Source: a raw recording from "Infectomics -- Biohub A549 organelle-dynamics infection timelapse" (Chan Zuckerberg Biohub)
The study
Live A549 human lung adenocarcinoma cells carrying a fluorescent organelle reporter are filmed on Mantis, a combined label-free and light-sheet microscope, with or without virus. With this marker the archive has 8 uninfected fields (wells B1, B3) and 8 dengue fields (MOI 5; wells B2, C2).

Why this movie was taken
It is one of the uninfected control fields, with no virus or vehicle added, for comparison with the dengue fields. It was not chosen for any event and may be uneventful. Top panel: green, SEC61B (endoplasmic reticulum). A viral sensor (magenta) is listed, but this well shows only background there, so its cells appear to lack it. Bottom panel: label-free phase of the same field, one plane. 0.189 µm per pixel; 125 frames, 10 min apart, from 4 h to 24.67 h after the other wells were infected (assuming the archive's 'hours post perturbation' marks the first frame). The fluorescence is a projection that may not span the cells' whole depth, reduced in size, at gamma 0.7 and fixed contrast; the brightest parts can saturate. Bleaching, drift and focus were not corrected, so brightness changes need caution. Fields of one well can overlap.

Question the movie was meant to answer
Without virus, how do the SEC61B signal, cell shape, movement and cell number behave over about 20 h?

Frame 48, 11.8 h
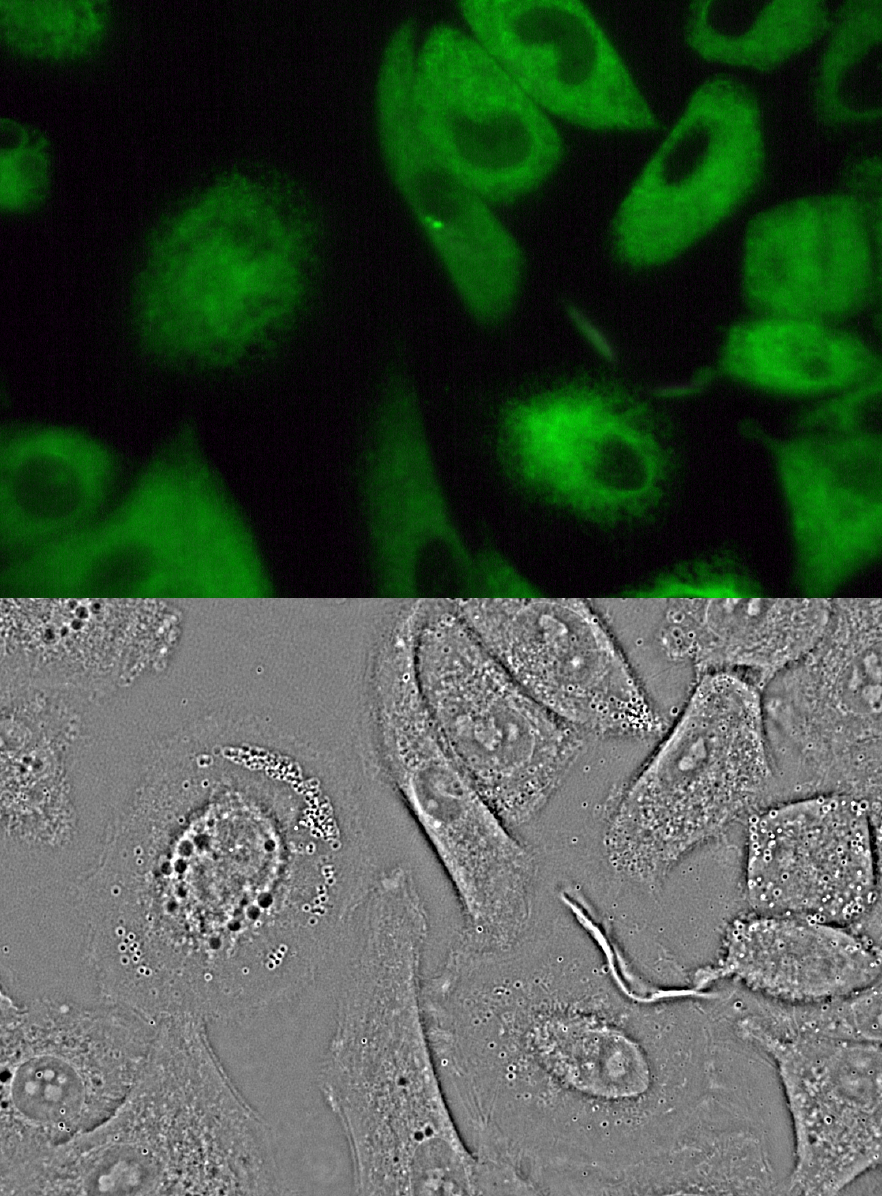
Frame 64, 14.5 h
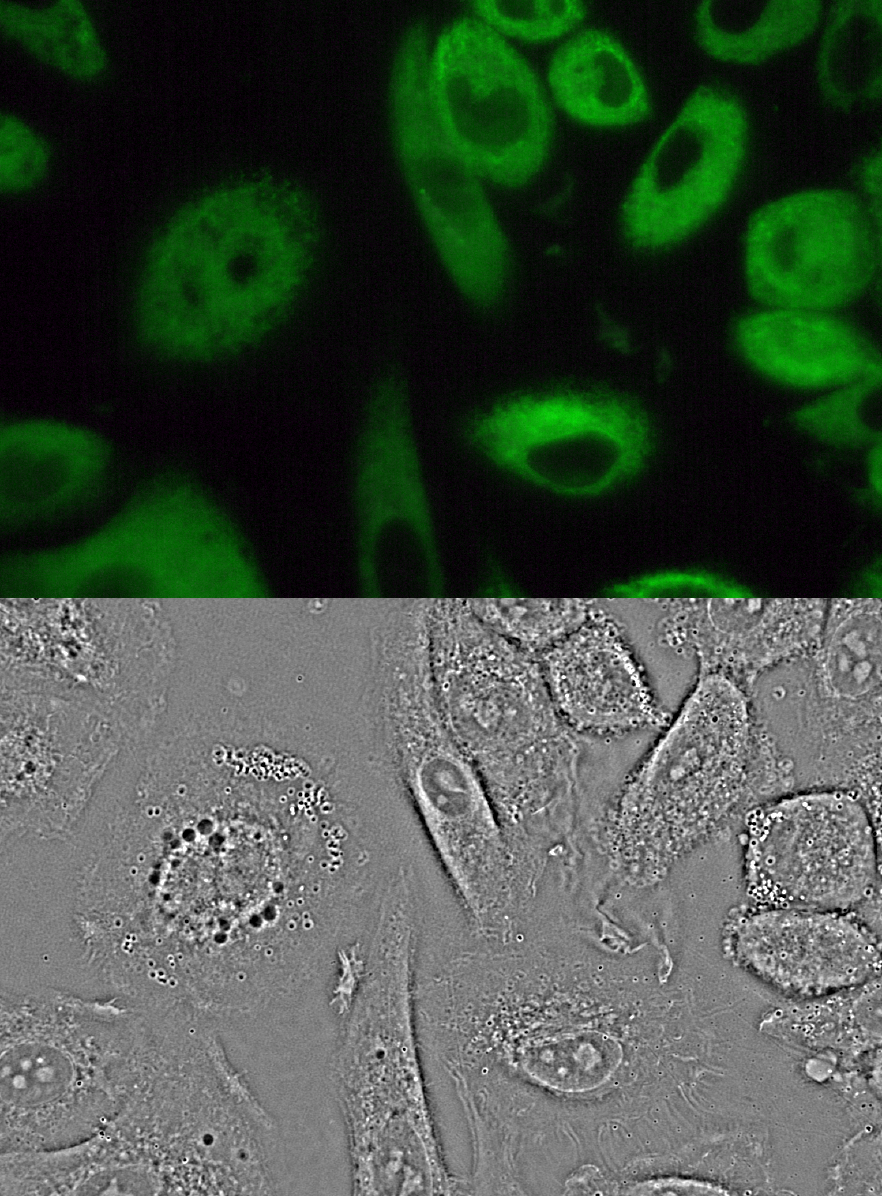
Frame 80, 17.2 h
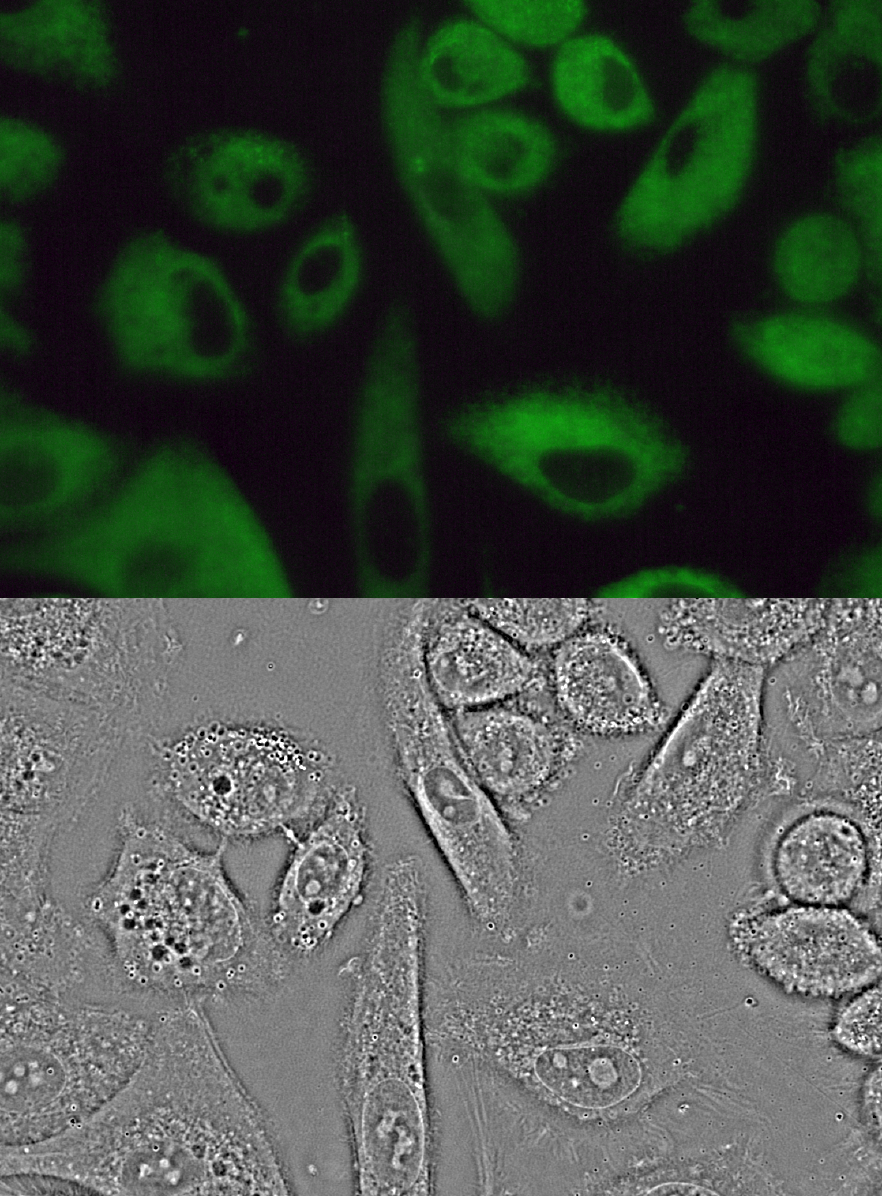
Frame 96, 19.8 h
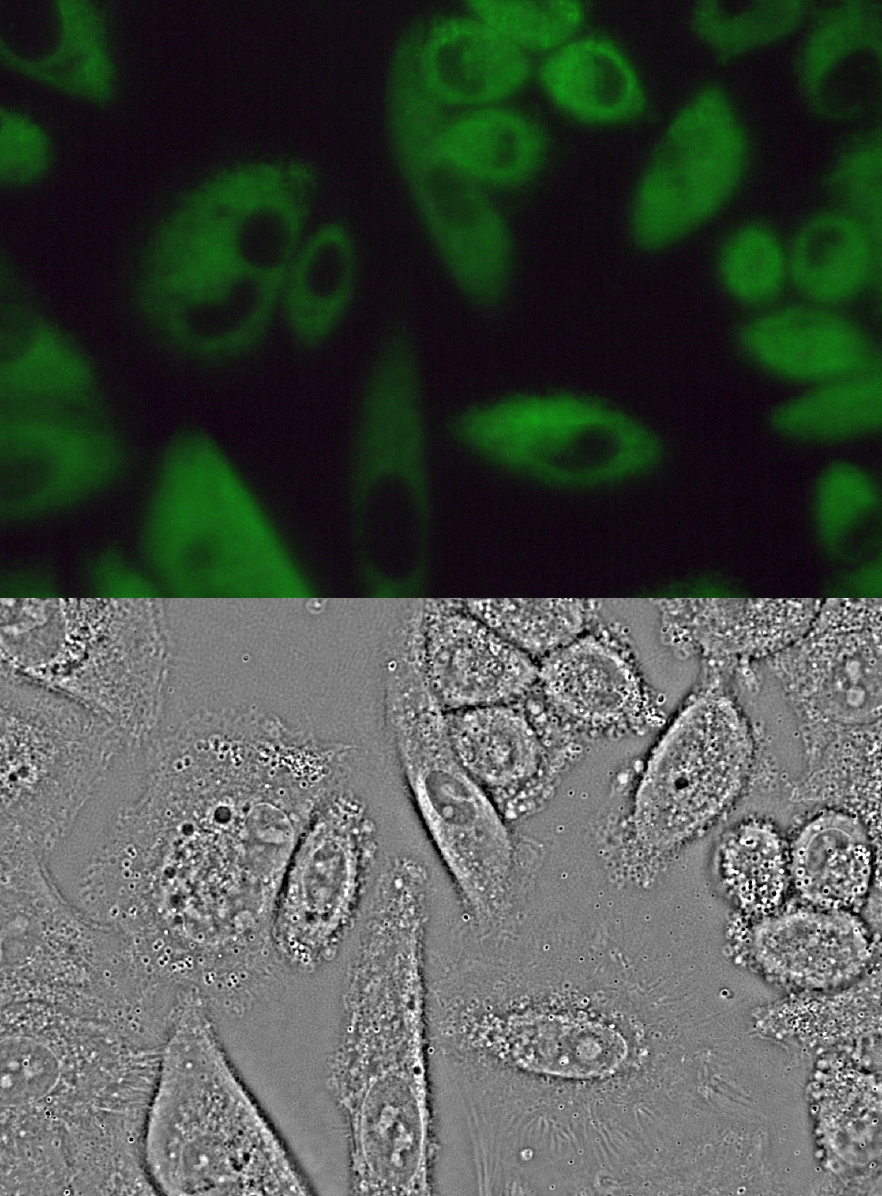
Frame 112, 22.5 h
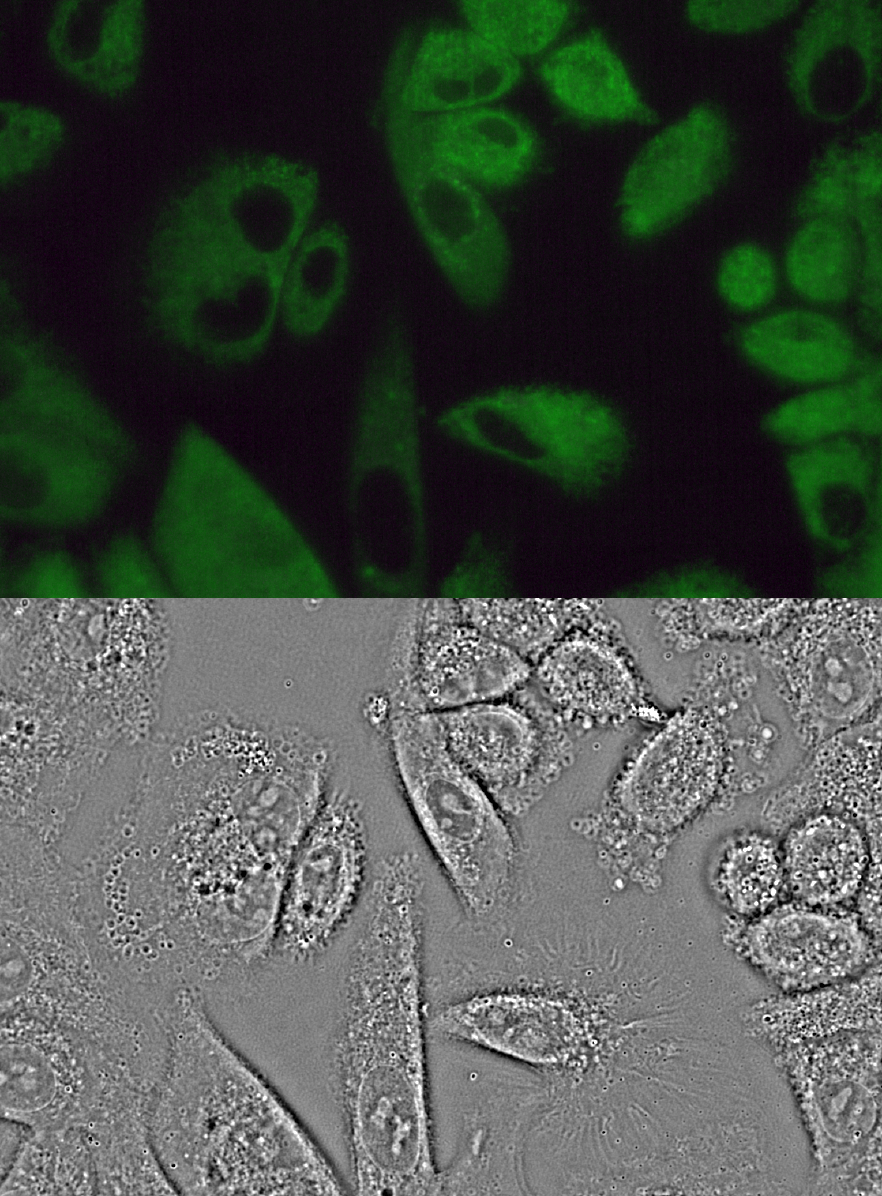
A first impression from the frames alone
Two of the three daughters merge, apparently not the pair with the clearest bridge. At 16.8-17.5 h a bright bridge seems to run between the small daughter and the upper daughter. By 18.2 h it is the upper and lower-left daughters that share one outline, with continuous ER around two nuclei and one common droplet field. Simple regression would be expected along an open bridge, so a wide hidden bridge, re-fusion or close overlap all deserve testing. Partial cytokinesis failure after tripolar mitosis is known; which pair fails, and after more than an hour as separate-looking cells, is the unusual part. The bridge assignment is my reading of small phase detail.

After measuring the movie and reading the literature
Three-way division: two daughters rejoin along thin bridge
In one uninfected lung cancer cell that appeared to have two nuclei and divided into three, two of the daughters apparently flowed back together about 90 minutes later along a thin visible bridge, and the resulting two-nucleus cell collapsed into blebs about six and a half hours after that.

What is missing comes first. No test here shows cytoplasmic continuity directly. My ER measure cannot tell fusion from contact: touching sisters score up to 0.62 and the third daughter, merely pressed against the pair, up to 1.10. A border test fails in frames 84-94. All claims concern one cell.

The mother is an isolated, droplet-rich A549 cell in an uninfected well; two nuclear holes in its ER signal suggest that it was binucleate. Between 15.67 and 15.83 h it splits into three unequal daughters.

The first reader was right that two daughters end up within one outline and that the brightest bridge ran between a different pair. Native-resolution phase corrects the rest. Three arms meet in a Y at 16.2-16.3 h. From 16.5 to 17.0 h there are two bridges: a short one with a bright swelling between the upper and small daughters, and a thinner, plainer one, 6-8 µm long, between the upper and lower-left daughters. The second belongs to the merging pair. It becomes a broad neck at 17.17 h and joining spreads from it. The puzzle of cells merging away from their bridge therefore disappears.

ER objects are separate through 17.17 h and joined from 17.33 h. That this is fusion rests mainly on phase. The droplet groups form one arc and later lie between the nuclei; a clear border faces the small daughter but not the merged pair in frames 95-121 (medians 133 and 75); and the pair rounds and blebs as one by 24.33 h while the small daughter stays intact. The projection could make overlapping ER look continuous, but the single-plane phase shows the same joining.

Best explanation: regression of one of two bridges after a probably tripolar mitosis, about 85%. Re-fusion and close overlap remain possible. A missing midbody on the regressing bridge is unproven; its brightness nearly overlaps the other's, and a normal bipolar bridge elsewhere becomes thin and hollow before separating.

The same sequence appeared in 0 of 5 other movies, surveyed coarsely. One showed a related event, a small daughter plus a binucleate one. About eight bipolar pairs did not rejoin, though several were followed for less than 90 min.

The record has no paper. The nearest paper, PMC3071733, already reports three daughters linked by two midbodies, two of which may fuse, in fibre-treated lung carcinoma cells; PMC4891019 is similar, and PMC13325660 reports spontaneous cases of cytokinesis failure. What is left is a well-resolved untreated example. It is ordinary biology.

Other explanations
1. Complete separation then true re-fusion, about 8%. For: the cells look separate for 80-90 min and ER in the bridge is at background. Against: the LL-U bridge is visible in frames 74-79 and joining starts there. Openness untested.
2. Tight contact or overlap without continuity, about 7%. For: contact with S alone raises the ER bottleneck as high as 1.10, and no border difference is measurable in frames 84-94. Against: in frames 95-121 the S border is clear (133) and U-LL is not (75), droplets sit in one field between the nuclei, and U+LL bleb as one while S does not.
3. Wide hidden bridge outside the phase plane: not seen; the ER projection has a dark gap to frame 80, but may not span the full depth. Cannot be excluded.
4. Focus or projection artefact: frames 77 and 89 are soft, and projection can make overlapping ER look continuous; but phase (one plane, not the projection) shows the same joining in many sharp frames. Unlikely.

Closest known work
NEAREST: PMC3071733 (opened, passages), chrysotile-treated HK2 lung carcinoma cells: tripolar metaphases gave three daughters linked by two midbodies, which stayed separate or had two of three fuse during cytokinesis, still linked to the intercellular bridge. Same: lung cancer cells, three daughters, two links, two fuse. Differs: fibre-treated, tubulin reporter. Left as new: only an untreated A549 example with phase and ER views of each bridge, and the pair's later collapse.

PMC4891019 (opened, passages), chrysotile, RPE-1 and LC-HK2: multipolar telophase gives three cells and two fuse; bridges regress after hours; some apparently separated daughters fuse. Same event class, treated cells.

PMC13325660 (opened, passages), spontaneous tripolar mitosis in MCF10A with polyploid progeny from cytokinesis failure during or after it. Same: spontaneous. Differs: cell type; no bridge-by-bridge account in passages read.

PMC6721694 (opened, passages), heat-stressed MGC-803 and MCF-7: visible bridges between daughters in failing cytokinesis.

PMC2289843 (opened, passages): segregation in multipolar mitoses; passages read do not describe daughter fusion.

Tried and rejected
ER bottleneck as proof of fusion: rejected, since contact alone reaches 0.62 in touching sisters and 1.10 for S. Dark-line border test: informative in frames 95-121, not in 84-94. Bridge brightness as a midbody test: nearly overlapping, clipped, one plane. Object areas at the lower threshold sometimes include S. Droplet crossing judged by eye at 10 min, not tracked. Every-fifth-frame survey gives no rate. Longer follow-up of bipolar pairs could not be viewed.

